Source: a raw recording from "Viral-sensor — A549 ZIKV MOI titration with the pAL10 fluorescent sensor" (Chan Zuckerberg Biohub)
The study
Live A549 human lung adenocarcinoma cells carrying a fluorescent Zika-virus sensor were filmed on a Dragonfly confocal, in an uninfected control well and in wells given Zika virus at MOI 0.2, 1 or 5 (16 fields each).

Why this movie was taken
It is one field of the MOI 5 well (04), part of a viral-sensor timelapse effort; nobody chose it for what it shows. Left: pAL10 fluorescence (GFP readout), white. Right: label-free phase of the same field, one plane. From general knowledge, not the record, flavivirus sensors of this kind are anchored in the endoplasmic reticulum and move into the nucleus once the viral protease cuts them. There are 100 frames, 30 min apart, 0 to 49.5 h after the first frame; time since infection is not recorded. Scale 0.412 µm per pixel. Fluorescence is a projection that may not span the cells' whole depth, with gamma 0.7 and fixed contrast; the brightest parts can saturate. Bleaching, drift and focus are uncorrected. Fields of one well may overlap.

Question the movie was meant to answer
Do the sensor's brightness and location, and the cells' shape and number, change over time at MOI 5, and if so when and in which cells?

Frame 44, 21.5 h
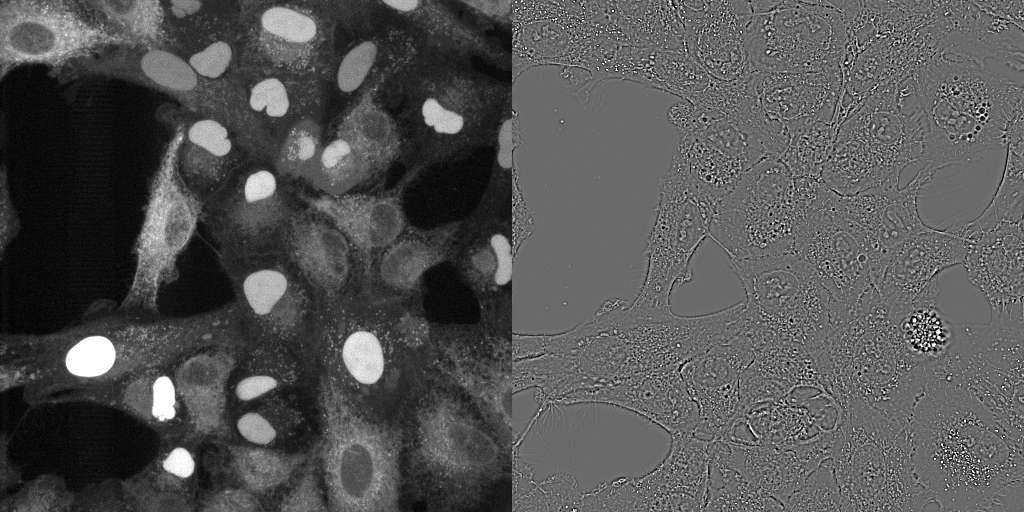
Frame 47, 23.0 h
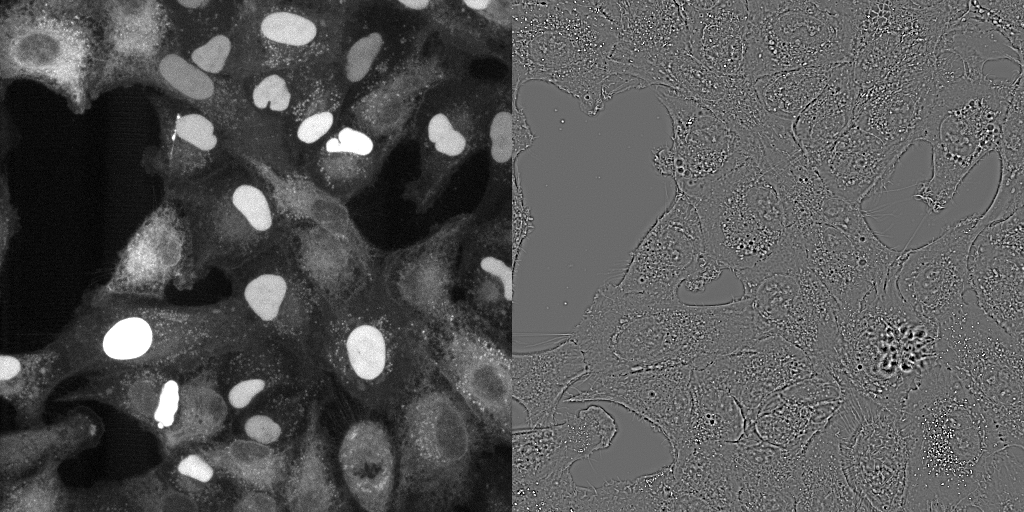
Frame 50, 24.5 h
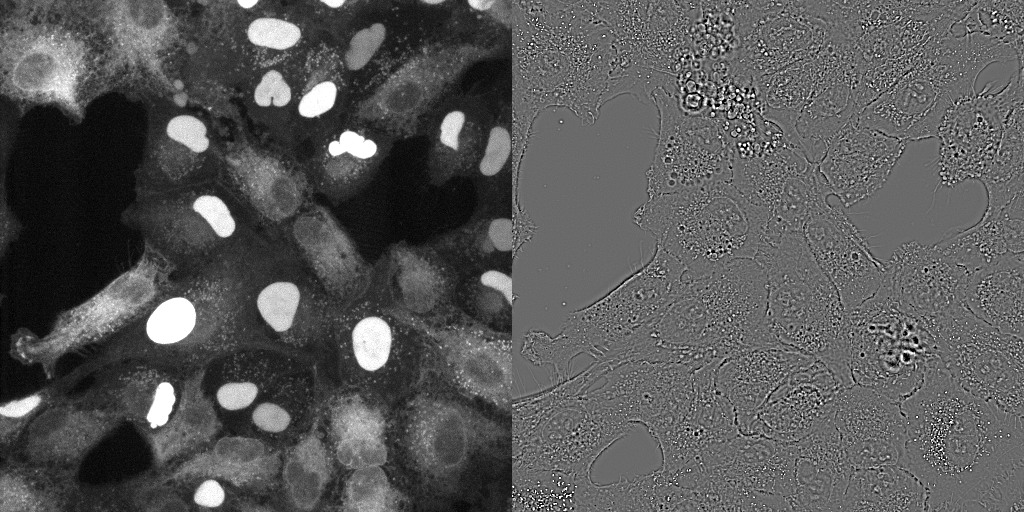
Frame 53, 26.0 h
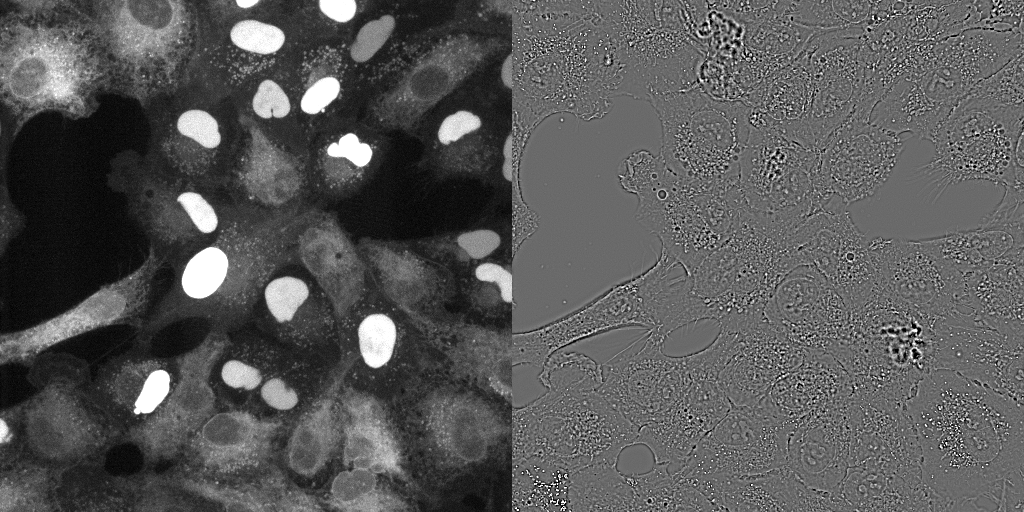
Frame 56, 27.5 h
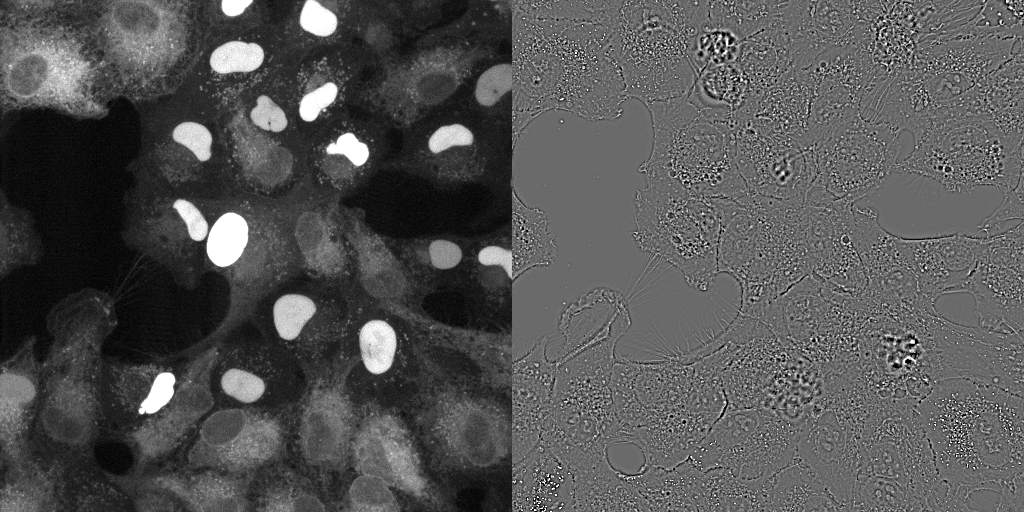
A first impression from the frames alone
Reporter vanishes within about one frame at death, suggesting a lytic step in apoptotic-looking deaths. When the envelope opens at mitosis, reporter stays in the cell and lights the whole body (18.5, 29.5 and 32.5 h). In most deaths the nuclear signal instead goes in about 30 min without a comparably bright body, leaving faint globules (for example 21 h, 24-24.5 h and 35.5 h). The mitotic cells act as an internal control for retention by an intact plasma membrane. Apoptosis should hold soluble protein longer, so early membrane permeabilisation, for instance a caspase-to-gasdermin route, is a plausible guess. The ninth death kept bright globules for hours, so leakiness may vary. Remains lifting out of the imaged depth is the main alternative.

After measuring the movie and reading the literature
Glow lost at death does not prove bursting
When Zika-infected cells die here, their nuclear glow usually drops out of view within about half an hour, but in 3 of 15 deaths checked bright globules then appear in the remains, so this loss cannot by itself be read as cells bursting; what happens in the other 12 is not settled.

The first reader saw that switched cells lose their nuclear glow almost at once when they die, whereas dividing cells keep it, and proposed early opening of the plasma membrane. The tests that would decide this (full depth, an impermeant dye, caspase and lysis readouts) cannot be run on these movies, and no uninfected death was found.

The sudden loss is real. In 15 deaths examined (10 main, 4 in another MOI 5 field, 1 at MOI 1), most nuclei go within one or two half-hour frames while remains persist in phase. Excess fluorescence over the remains was mostly below about 0.35 of the nuclear signal, against 0.5-1.6 in 6 of 9 mitoses.

Reading the loss as leakage fails in 3 of 15. In the frame-62 death, bright pixels number 674, 0, 161, 133, 0, and the returning globules coincide with phase blebs. The isolated frame-68 death falls from 701 to 0 and climbs to 190. One in the second field goes 605, 0, 103, 0. Reporter lost to the medium would not return, so at least part was retained. That is seen; membrane closure and lift-off are inferred.

For the other 12 the answer is open. In five crowded main deaths the fluorescence at the remains matches their surroundings, as if the remains lay above the layer, but a maximum projection would hide leaked remains equally well. Some early globules are at least as bright, relative to the nucleus, as two mitotic bodies, though these are selected peaks. Against my reading, three nuclei dim while still in view: main 58 and 64 while shrinking, and main 54 by about a third before rounding. The last may be reporter spreading into the cytoplasm, or leak.

The mitotic comparison is also imperfect: some living cells lose apparent signal at their roundest and regain it. One at MOI 1 seems to vanish by eye, but its measured intensity did not fall because neighbours overlap.

The projection could have produced the finding: the record warns that it may not span the cells' depth, and a projection need not conserve total signal. I put lift-off as the main cause across all 15 at about 55%, with lysis in most deaths at 20% and a mixture at 20%. Gasdermin E cleavage and LDH release in Zika-infected A549 are already published (PMC9381041), so lysis is plausible and not a new idea. What remains is a caution: loss of reporter from this projection is not a lysis marker.

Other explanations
1. Early lytic step (for example gasdermin E) in most deaths: about 20%. For: GSDME cleavage and LDH release are reported in Zika-infected A549 (PMC9381041); 12 of 15 show no clear return; nuclei in main 54, 58 and 64 dim in view. Against: globules return in 3 of 15; visible globules in main 42 and 49 are not dimmer than two mitotic bodies. Permeability is untested.
2. Mixed: some blebs stay sealed while the main body or other cells leak: about 20%. For: in the 3 returning deaths only some globules are bright and bright area recovers to at most about a quarter of the nuclear value. Against: no positive sign of leak; visibility alone also changes.
3. Projection or brightness effects without lift-off (maximum projection under-reporting rounded bodies, concentration on shrinkage, quenching): about 5% as sole cause. Shrinkage could contribute to the rise in main 68, but not easily to bright-dark-bright-dark in main 62 and other4 66.
4. Bleaching or spliced frames: neighbours stay bright and no frames repeat; rejected. Clipping affects ratios only.

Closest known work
Nearest opened: PMC9381041 (passages). Zika virus induces gasdermin E cleavage, LDH release and pyroptotic morphology in several lines including A549 at MOI 1 (72 h phase images). Same virus, cell line and proposed mechanism; differs in using population assays, not reporter loss in single cells. What is left as new here is only a caution about reading loss from this projection.
PMC9640912 (passages): ER-anchored, protease-released, nuclear-localising flavivirus reporter in live imaging. Same sensor principle; passages read concern translocation, not death.
PMC8720079 (passages): GSDME and dextran influx/efflux in secondary necrosis of L929 cells; gradual pore formation, efflux independent of GSDME. Same leak question, no virus.
Search entries only: PMC6288192, PMC12697764, PMC5682879, on GSDME in secondary necrosis and separation of death from lysis; PMC10066035, extrusion of enterovirus-infected cells from organoids.

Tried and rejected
Track ends alone mixed deaths, mitoses, tracking breaks and ER-bright cells; events were sorted by eye, so the 15 are not a complete or random sample. Phase-texture onset as death detector picked up mitoses and textured living cells in the control. Integrated excess was polluted in crowded fields. Automatic globule counts recover main 62 and main 68 but miss other4 66 and count neighbours in main 53 and 54, so a zero there is weak evidence. Median intensity in the other9 rounding cell did not fall (0.19 to 0.18), which goes against my visual reading of frame 72. Remains-versus-ring intensity cannot separate lifted from leaked remains if the projection is a maximum.

